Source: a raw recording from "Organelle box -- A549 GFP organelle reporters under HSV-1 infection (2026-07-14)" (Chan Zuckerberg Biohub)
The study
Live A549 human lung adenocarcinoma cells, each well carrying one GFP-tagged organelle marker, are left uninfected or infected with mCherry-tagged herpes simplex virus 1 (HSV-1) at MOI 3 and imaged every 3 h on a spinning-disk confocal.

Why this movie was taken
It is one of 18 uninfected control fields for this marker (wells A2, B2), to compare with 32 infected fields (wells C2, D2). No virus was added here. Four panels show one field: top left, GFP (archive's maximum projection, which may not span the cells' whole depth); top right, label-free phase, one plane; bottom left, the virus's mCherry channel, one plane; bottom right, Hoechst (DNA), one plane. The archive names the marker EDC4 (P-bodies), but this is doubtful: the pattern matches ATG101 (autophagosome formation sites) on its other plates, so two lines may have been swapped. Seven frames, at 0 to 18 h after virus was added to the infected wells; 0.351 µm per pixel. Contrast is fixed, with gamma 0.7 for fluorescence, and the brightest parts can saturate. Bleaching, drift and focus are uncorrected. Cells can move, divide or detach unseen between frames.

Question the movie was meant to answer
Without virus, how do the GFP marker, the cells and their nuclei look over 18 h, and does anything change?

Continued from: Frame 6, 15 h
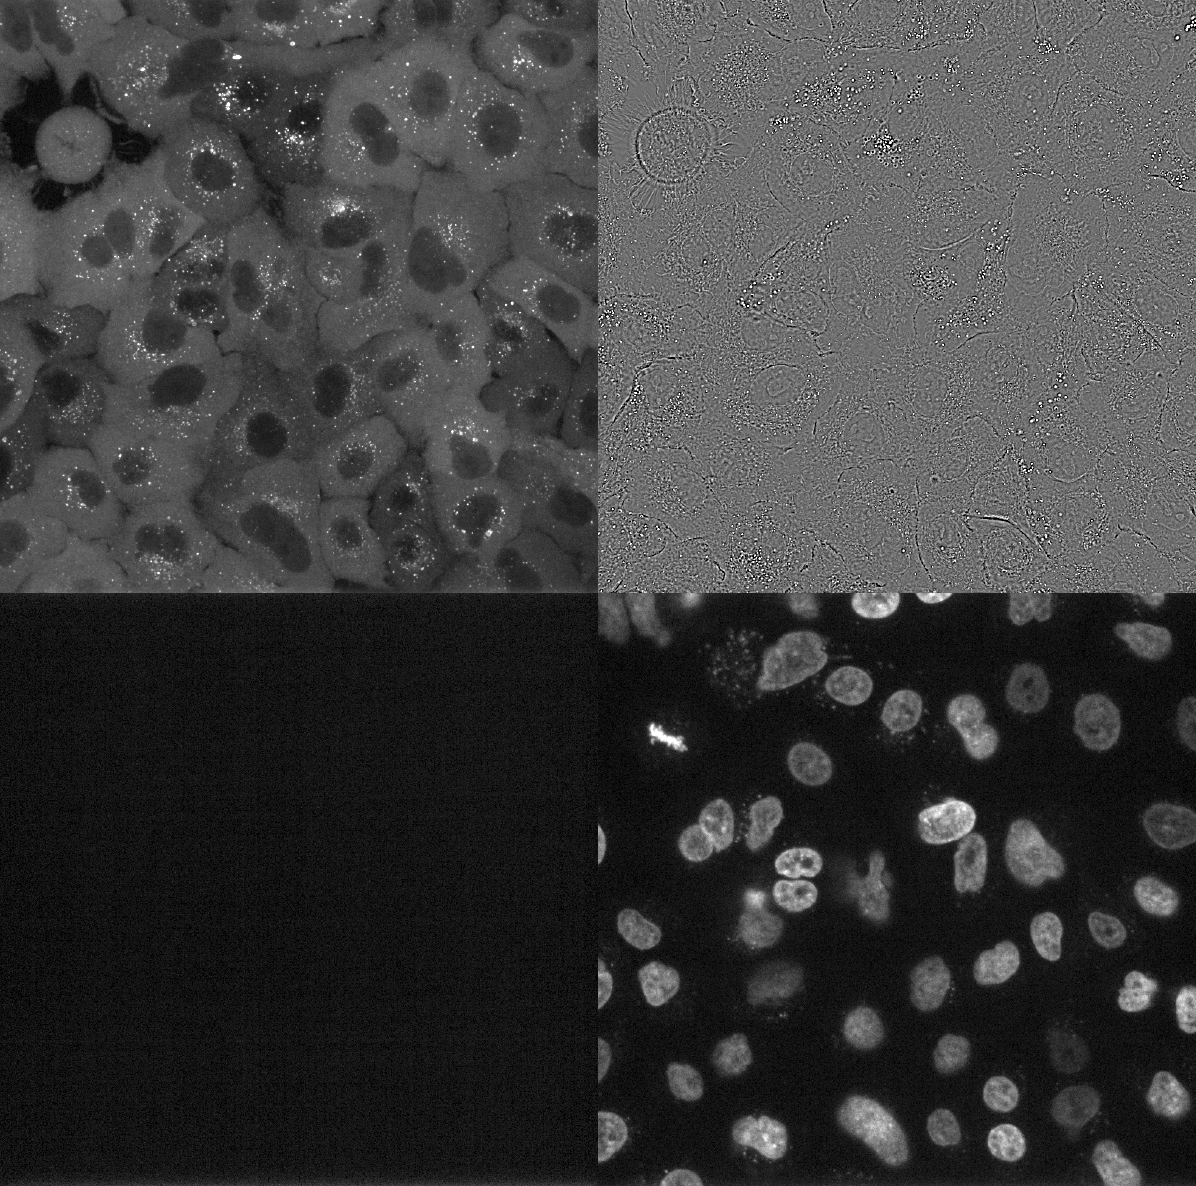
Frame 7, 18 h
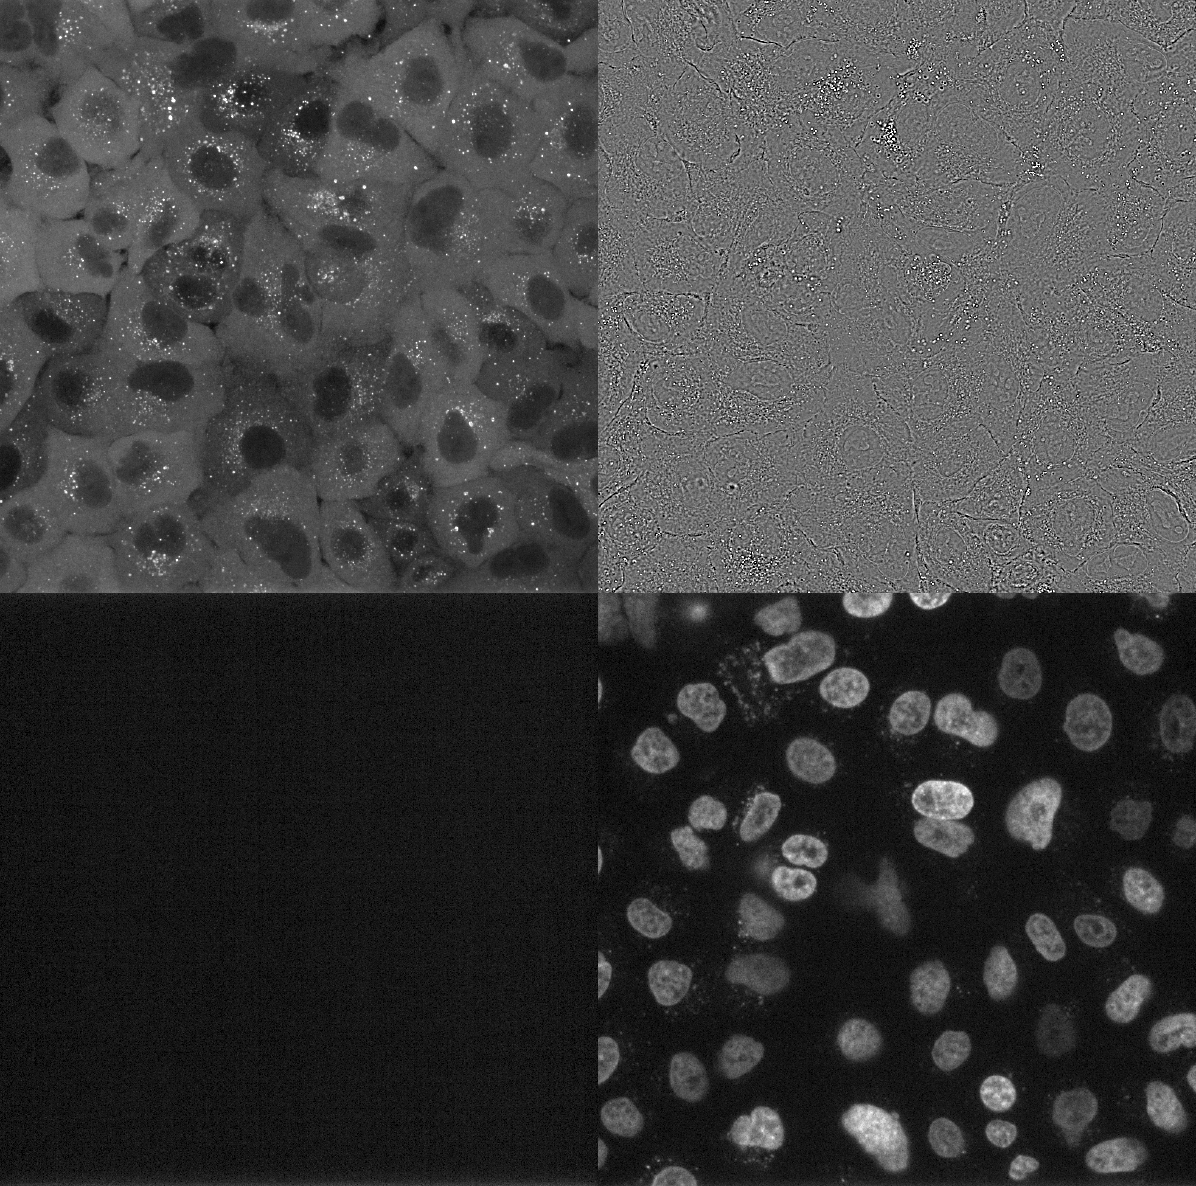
The A549 cell in metaphase at 15 h has divided and rejoined the sheet. Two decondensed nuclei lie on opposite sides of the former plate, along the expected spindle axis, and the flattened daughters have covered the exposed substrate. GFP exclusion is clear in one nucleus and weaker in the other, where cytoplasm above it may show through the projection. Each daughter has about 30 puncta, so the mother's original number is restored. This third example makes reversible thinning of puncta in mitosis more convincing, but does not identify the marker.

Two more divisions probably fell between frames. A large nucleus at the right edge has been replaced by two smaller ones. The lower of the small-nucleus pair, whose Hoechst signal had been rising, has given way to two nuclei with roughly a third of that signal each, in separate puncta-bearing cells. The lobed newborn nucleus at the right is now larger and oval, as expected while a nucleus rebuilds after mitosis. The vesicle-laden pair now stands as two cells with different GFP levels and a border between them, so it is no longer one binucleate cell. The pyknotic lump is a faint blur, from digestion or defocus.

Over 18 h, then, this uninfected field stays viable, proliferative and punctate as it approaches confluence, without mCherry signal. The clearest marker changes are tied to the cell cycle.

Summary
These uninfected A549 cells keep a GFP-tagged protein in two forms: a soluble cytoplasmic pool kept out of interphase nuclei, and many puncta, often clustered beside the nucleus. The balance shifts mainly with the cell cycle. At 0 h the cells form islands with gaps, covering about 70% of the field. By 3 h, two rounded cells and a ragged, two-nucleus neighbour have spread, while one small nucleus has collapsed, the only probable death noted. By 18 h the neighbour is clearly two cells. A metaphase cell at 6 h keeps about 40 of 90 puncta; by 9 h its two daughters share about 80. A prometaphase cell at 12 h keeps about 30 of 54, and its daughters share nearly 50 by 15 h. A rounded metaphase cell at 15 h keeps about 15 of nearly 60, and its daughters share about 60 by 18 h. Other divisions, probably missed between frames, are inferred from large nuclei replaced by smaller pairs. Migration, spreading and division fill about 99% of the field by 18 h, with roughly half again as many nuclei, though some cells may have moved in.

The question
The movie answers this partly. In this field, cells without virus stay attached and proliferative, interphase cells keep puncta and GFP-poor nuclei throughout, and mCherry stays at background; in an infected field the same channel lights up by 9 h. The main changes are crowding (0 versus 18 h) and a partial, reversible thinning of puncta in mitosis (6 to 9 h, 12 to 15 h, 15 to 18 h). Puncta per cell area change little, about 42 to 38 per 1000 µm², but total puncta rise more slowly than nuclei, so each nucleus has somewhat fewer. Three other control fields also grew steadily, with a steeper early fall in puncta density as cells spread. Lobed nuclei, extranuclear Hoechst specks and occasional collapsed DNA occur without HSV-1, so none alone indicates infection. The movie does not settle whether the marker is EDC4 or ATG101. Subtle Hoechst trends are uncertain because focus varies, and these fields cannot represent all 18 controls.

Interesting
1. Puncta thin out in mitosis but many survive. The fall ranges from about half to three quarters in three cells, and mitotic cells in other control fields also range from near-normal puncta density to almost none. P-bodies become undetectable in mitosis in U2OS cells [PMC3534667], and ATG13 puncta, which last about 3 min, are repressed [PMC7138195]. Survivors therefore argue mildly against either simple reading, and some could be longer-lived bodies such as lysosomes. I am fairly confident of the fall, not of its cause; rounding could hide puncta. Test with z-stacks every 5 min, mitotic kinase inhibitors, and DCP1A, ATG13 and LAMP1 co-staining.

2. Extranuclear Hoechst specks lie on GFP puncta more often than chance. In every frame about 16 to 39% have a punctum within 0.7 µm, against 8 to 15% when specks are shifted locally. Dye-filled lysosomes, or autofluorescent bodies visible in both channels, are possible, so a minority of puncta may not report the tagged protein. The excess is moderately sure; true overlap is unproven because GFP is a projection and Hoechst one plane. Test with LysoTracker, Hoechst-free wells and GFP-negative parental cells.

3. The lower cell of the small-nucleus pair probably divided between 15 and 18 h. Its nucleus grew from about 100 to 175 µm², its Hoechst signal rose, and two nuclei with roughly a third of that signal each then appeared in separate cells. If the pair were newborn at 0 h, its cycle took under about 18 h. The birth time is a guess, and single-plane Hoechst is a rough measure of DNA. Test with faster lineage imaging, a FUCCI reporter and DNA-content measurement.

